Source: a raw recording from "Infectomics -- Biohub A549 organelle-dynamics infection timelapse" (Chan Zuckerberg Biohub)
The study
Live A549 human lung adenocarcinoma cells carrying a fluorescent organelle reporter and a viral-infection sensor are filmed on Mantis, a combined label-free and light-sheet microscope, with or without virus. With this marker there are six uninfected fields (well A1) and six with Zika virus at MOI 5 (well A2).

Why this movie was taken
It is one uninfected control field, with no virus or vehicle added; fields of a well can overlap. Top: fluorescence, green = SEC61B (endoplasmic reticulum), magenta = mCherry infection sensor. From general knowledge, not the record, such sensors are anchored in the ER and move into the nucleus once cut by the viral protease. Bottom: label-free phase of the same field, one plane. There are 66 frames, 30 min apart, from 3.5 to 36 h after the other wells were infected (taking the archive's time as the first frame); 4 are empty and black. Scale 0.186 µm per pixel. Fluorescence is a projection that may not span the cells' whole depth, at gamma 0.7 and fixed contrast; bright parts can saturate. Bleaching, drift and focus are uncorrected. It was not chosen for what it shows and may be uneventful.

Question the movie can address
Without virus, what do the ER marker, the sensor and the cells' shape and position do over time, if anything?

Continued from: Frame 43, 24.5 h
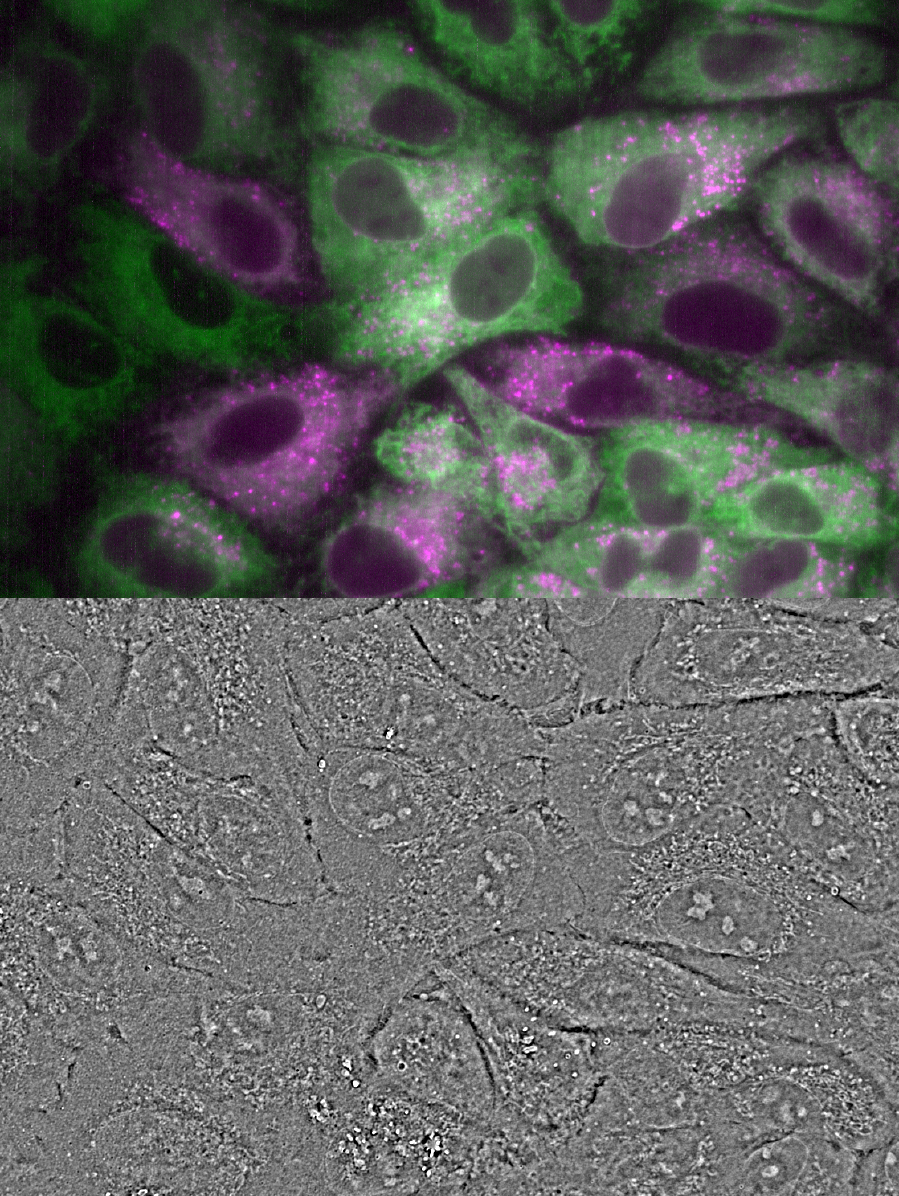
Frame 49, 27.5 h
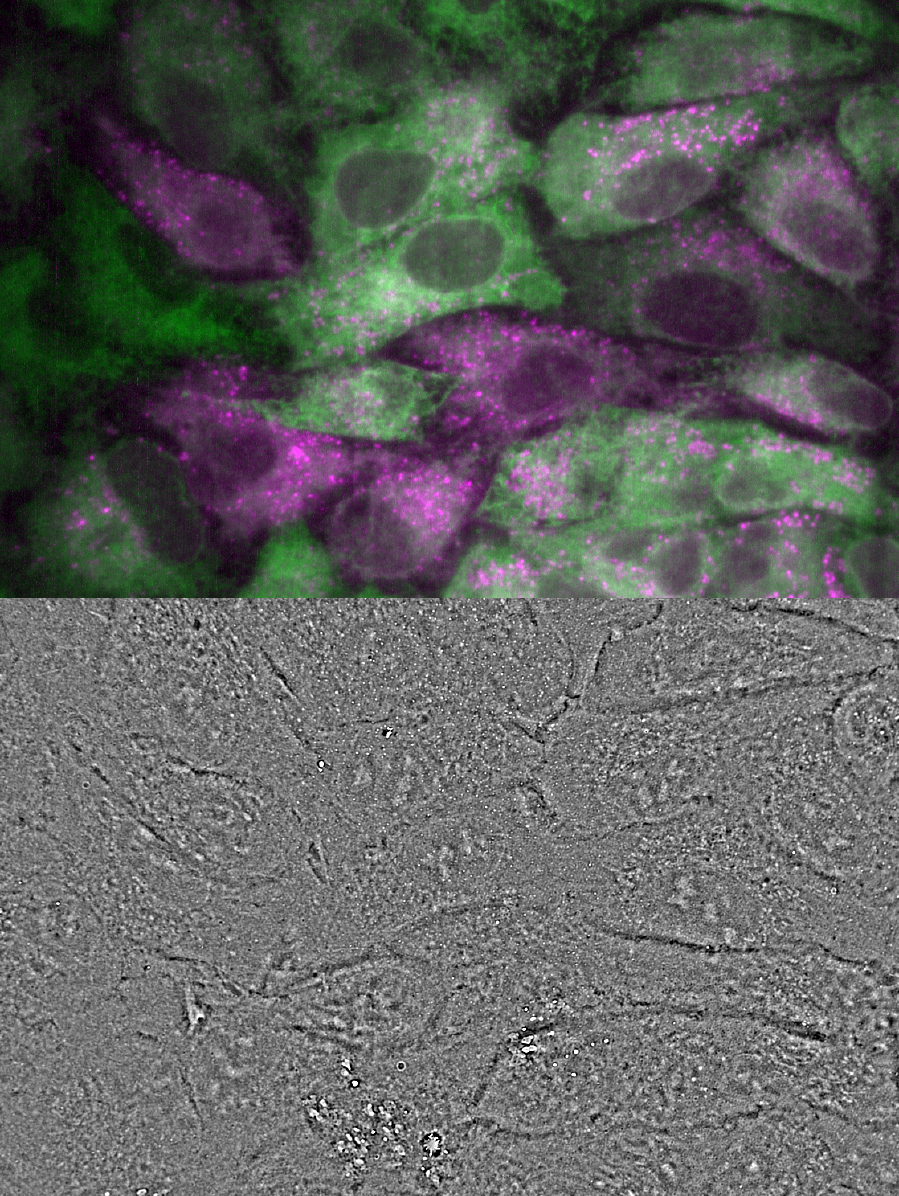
The sisters born near 15 h have separated and are re-spreading, so the left one's contraction was not early death. By 25.0 h the right sister had retracted its long process and rounded against its right-hand neighbour, while the left had shifted away, leaving a dark gap between them. The left then lengthened into a spindle with pointed, ER-laced ends; the right flattened into a lacy ER network along the sheet. The sensor-rich cells above and below broadened into the gap, largely closing it by 26.5–27.5 h, probably by crawling into free space.

The lower central cell's nucleus turned from oblique to nearly horizontal by 26.0 h, perhaps under cytoskeletal forces as neighbours moved. At the right edge, a cell withdrew to a strip and a rounded cell appeared in phase at 26.5 h; a compact, then spreading cell followed. Retraction and return or division could explain this, but no chromosome separation was visible.

Several nuclei look hazier as focus worsens, with ER haze also rising, so this does not indicate sensor release.

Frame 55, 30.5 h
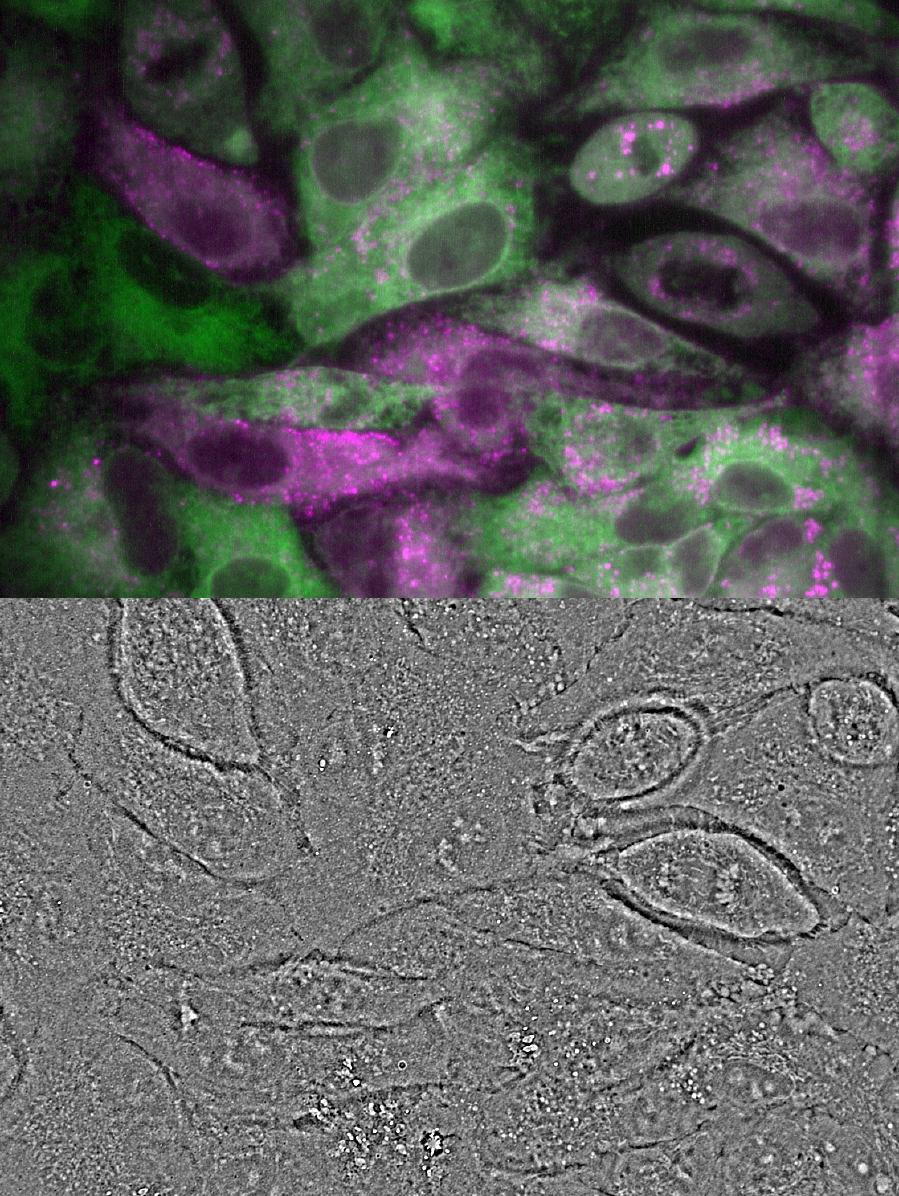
Three cells are probably entering mitosis almost together. The two right-hand neighbours still had smooth nuclei at 29.5 h. By 30.0 h both had drawn in to sharp edges, and the lower one had lost its nuclear outline, with ER and sensor puncta crossing the old nuclear area. This fits envelope breakdown between frames. By 30.5 h both are compact within thick phase rims, and the lower has an irregular ER-free centre ringed by puncta, likely condensed chromosomes. The upper-left cell rounded within the last 30 min around a dark bar, perhaps a metaphase plate. No separated daughters are visible yet, so the outcomes are open. The near-synchrony could be chance or a cell-cycle phase shared since the earlier divisions; I cannot trace the lineages.

Meanwhile the right-hand spindle-shaped cell crawled leftward, and the lower-left sensor-rich cell stretched along the left sister. The central sensor-rich nucleus became deeply bent from 29.5 h, perhaps squeezed. Intact nuclei still show no concentrated sensor.

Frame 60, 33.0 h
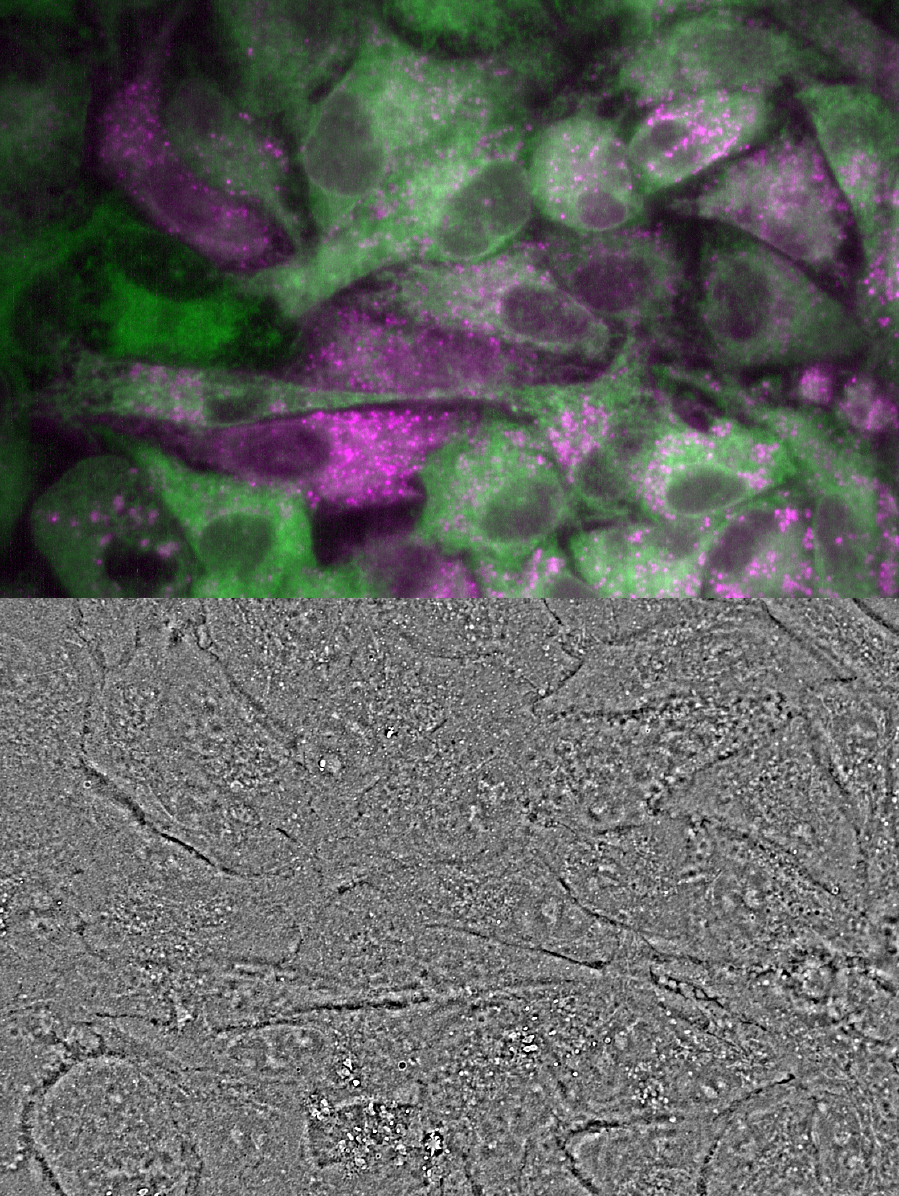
All three rounded cells were in mitosis. The two on the right had each split by 31.0 h, but their daughters then diverged. The lower pair regained clear, rimmed nuclei by 31.5 h and by 33.0 h has flattened around large ovals. The upper pair lost its phase rims quickly yet stays compact, with small nuclei and crowded sensor puncta, perhaps because neighbours leave less room. In its right daughter the nucleus re-formed as a ring around a bright sensor cluster at 31.5–32.0 h; by 32.5 h a cleft joined that hole to the cytoplasm. The cluster was probably caught in a fold as the envelope closed, so even without virus a punctum can appear inside a nuclear outline. The upper-left cell divided by 31.0 h, when its sister's rim showed at the field edge beyond a dark gap; the inner daughter now has one large nucleus.

Another cell, at the lower left, has probably entered mitosis: its ER coarsened at 32.5 h, and it is now rounded around an irregular ER-free area.

At the right edge, a cell rounded at 32.0 h, and several small spheres followed, leaving sensor-bearing bodies. Blebbing at mitotic exit or apoptosis could explain them; without a death marker the outcome is open.

The left sister born near 15 h has sent a thin ER-filled process between the sensor-rich cells. Daughter nuclei hold only faint sensor haze, without clear build-up.

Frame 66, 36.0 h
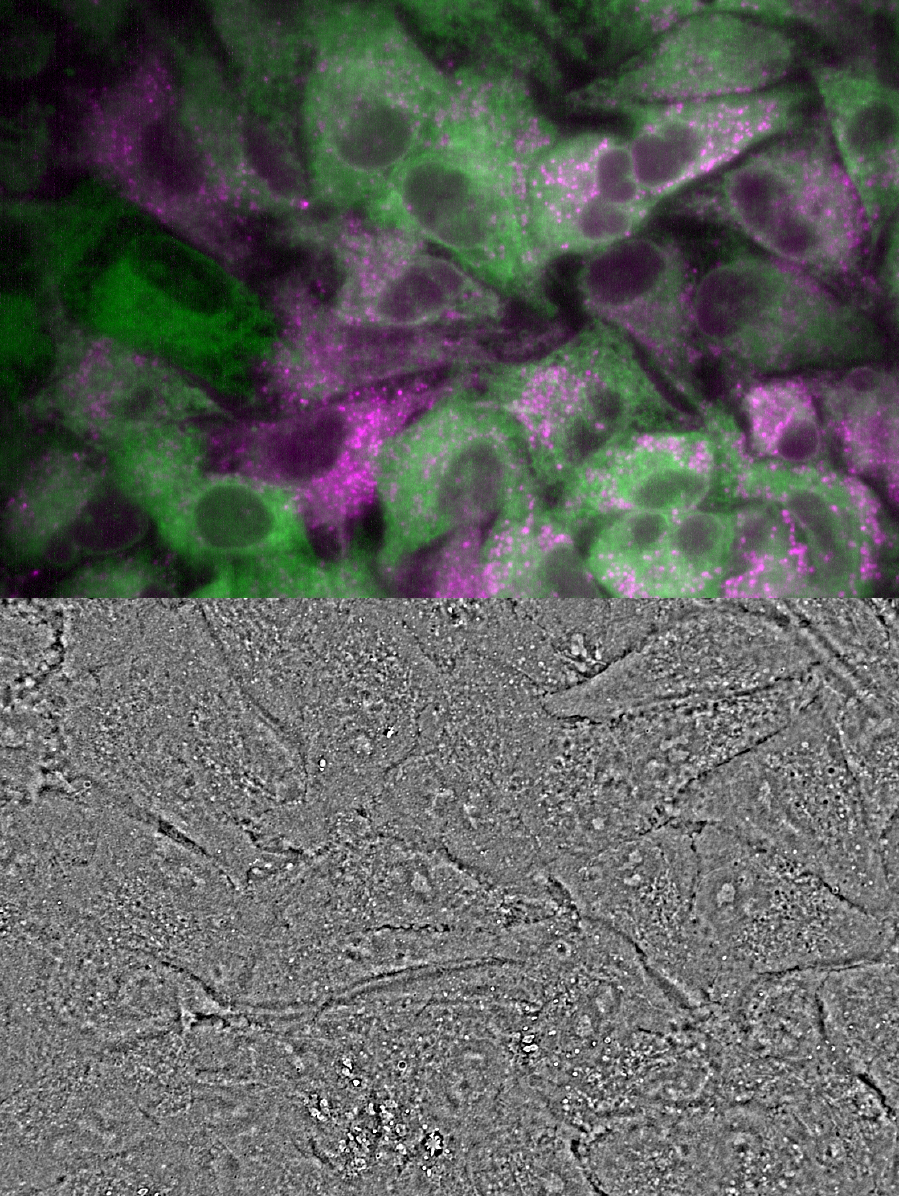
At the right edge, the blebbing cell was completing division, not dying. Its sensor-bearing spheres flattened by 33.5 h, and from 34.0–34.5 h two adjoining, sensor-rich cells with dark nuclear areas lie there, parted by a border that phase shows clearly by 35.0–35.5 h. Chromosome separation itself was missed, so division with vigorous surface blebbing remains an inference, but a strong one. The smaller daughter has two rounded nuclear compartments by 35.5 h.

In the upper mitotic pair, the left daughter flattened by 33.5 h, but its nucleus has become two small rimmed compartments beside its sister's larger nucleus; lobing or missegregation could explain this. The lower-left rounded cell flattened within 30 min and a rimmed nucleus now lies there, consistent with completed mitosis.

The left sister born near 15 h withdrew its thin process and re-spread as a broad, lacy cell. The central cell crawled left, opening a gap, while the large nucleus above it creased anew.

Over 32.5 h without virus, cells divided, folded their nuclei and moved, yet clearly seen nuclei showed no sustained sensor build-up.

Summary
A549 cells form a sheet that is continually renewed and rearranged. SEC61B reports the ER and its continuation, the nuclear envelope, so it also traces each division. Cells retracted and rounded, and ER surrounded irregular or bar-shaped exclusion zones, probably chromosomes. Daughters appeared within a frame or two, and rims and enlarged nuclei returned over roughly 0.5–2 h. This was seen at 4.0–5.5, 5.5–6.5 and 8.5–11.0 h, including the SEC61B-rich cell at 8.5–9.5 h, then at 14.5–15.0 and 30.5–31.0 h, and probably at 33.0–33.5 h. Daughters inherited ER and sensor puncta, then re-spread at different speeds; one stayed compact until about 18 h, and its sister crawled past it (20.5–21.5 h). Between divisions, cells crawled, overlapped and retracted, and neighbours largely closed the gaps (22.0–27.5 h), although another gap was open at 36.0 h. Nuclei creased and smoothed as cells moved, perhaps under cytoskeletal force or squeezing. No death was established: the cell blebbing at 32.5–33.0 h gave way to two adjoining cells by 34.5 h, and one blebbing at the left edge at 3.5 h was probably the flat cell with a rimmed nucleus seen there by 5.5 h.

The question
The movie answers partly. Without virus, SEC61B kept its perinuclear and reticular pattern in interphase, reorganising with rounding and re-spreading. The sensor stayed mostly in cytoplasmic puncta, with faint nuclear haze but no sustained nuclear build-up in clearly seen nuclei (3.5, 12.5, 24.5 and 36.0 h), including daughters after division (5.5–6.5, 9.5–11.0 h). Sampled nuclei held about 0.4–0.9 times the sensor signal around them, whereas three nuclei in a Zika-infected field of the same plate held 1.8–3.5 times at 20 h, so the sensor can respond. Shape and position changed greatly through division, spreading and migration. Slow intensity trends remain unclear: the brightest SEC61B signal fell by about 40%, which bleaching could explain, and the median sensor signal roughly doubled, but part of that rise was a step near 18.5 h shared by other fields, including an infected one. Focus also failed at 25.5 h, and some nuclei were hidden. Low sensor expression could also hide weak release. One uninfected field cannot show which behaviours infection alters.

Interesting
First, nuclei repeatedly fold and smooth (7.5–9.5, 13.0–15.0 h), one re-formed as a ring around a sensor cluster (31.5–32.5 h), and one daughter shows two rimmed compartments at 36.0 h. Reversible folding is fairly certain; whether some compartments are separate, missegregated nuclei is not. A cluster caught in a fold could be mistaken for nuclear sensor. Three-dimensional imaging with DNA and lamin markers, with actomyosin or microtubule inhibition, would test structure and force.

Second, the SEC61B-rich, sensor-poor cell passed this state to both daughters (9.5 h), and such a cell persists in that area at 36.0 h. Heritable transgene expression is likely, though later lineage is less certain. Sorting clones and measuring copy number, transcripts and both proteins would test it and show whether sensor-poor cells miss infections.

Third, sensor puncta persist without virus and grow more numerous: about 930 detectable spots in the field at 4.0–5.5 h against about 1,200–1,300 at 33.0–36.0 h, with a similar rise in another uninfected field. Persistence is clear; the cause of the increase is not, given more cells, focus and projection. They could be lysosomal mCherry, ER-phagy cargo or aggregates. LAMP1 or LysoTracker co-imaging, with lysosome or autophagy inhibition, would distinguish these.

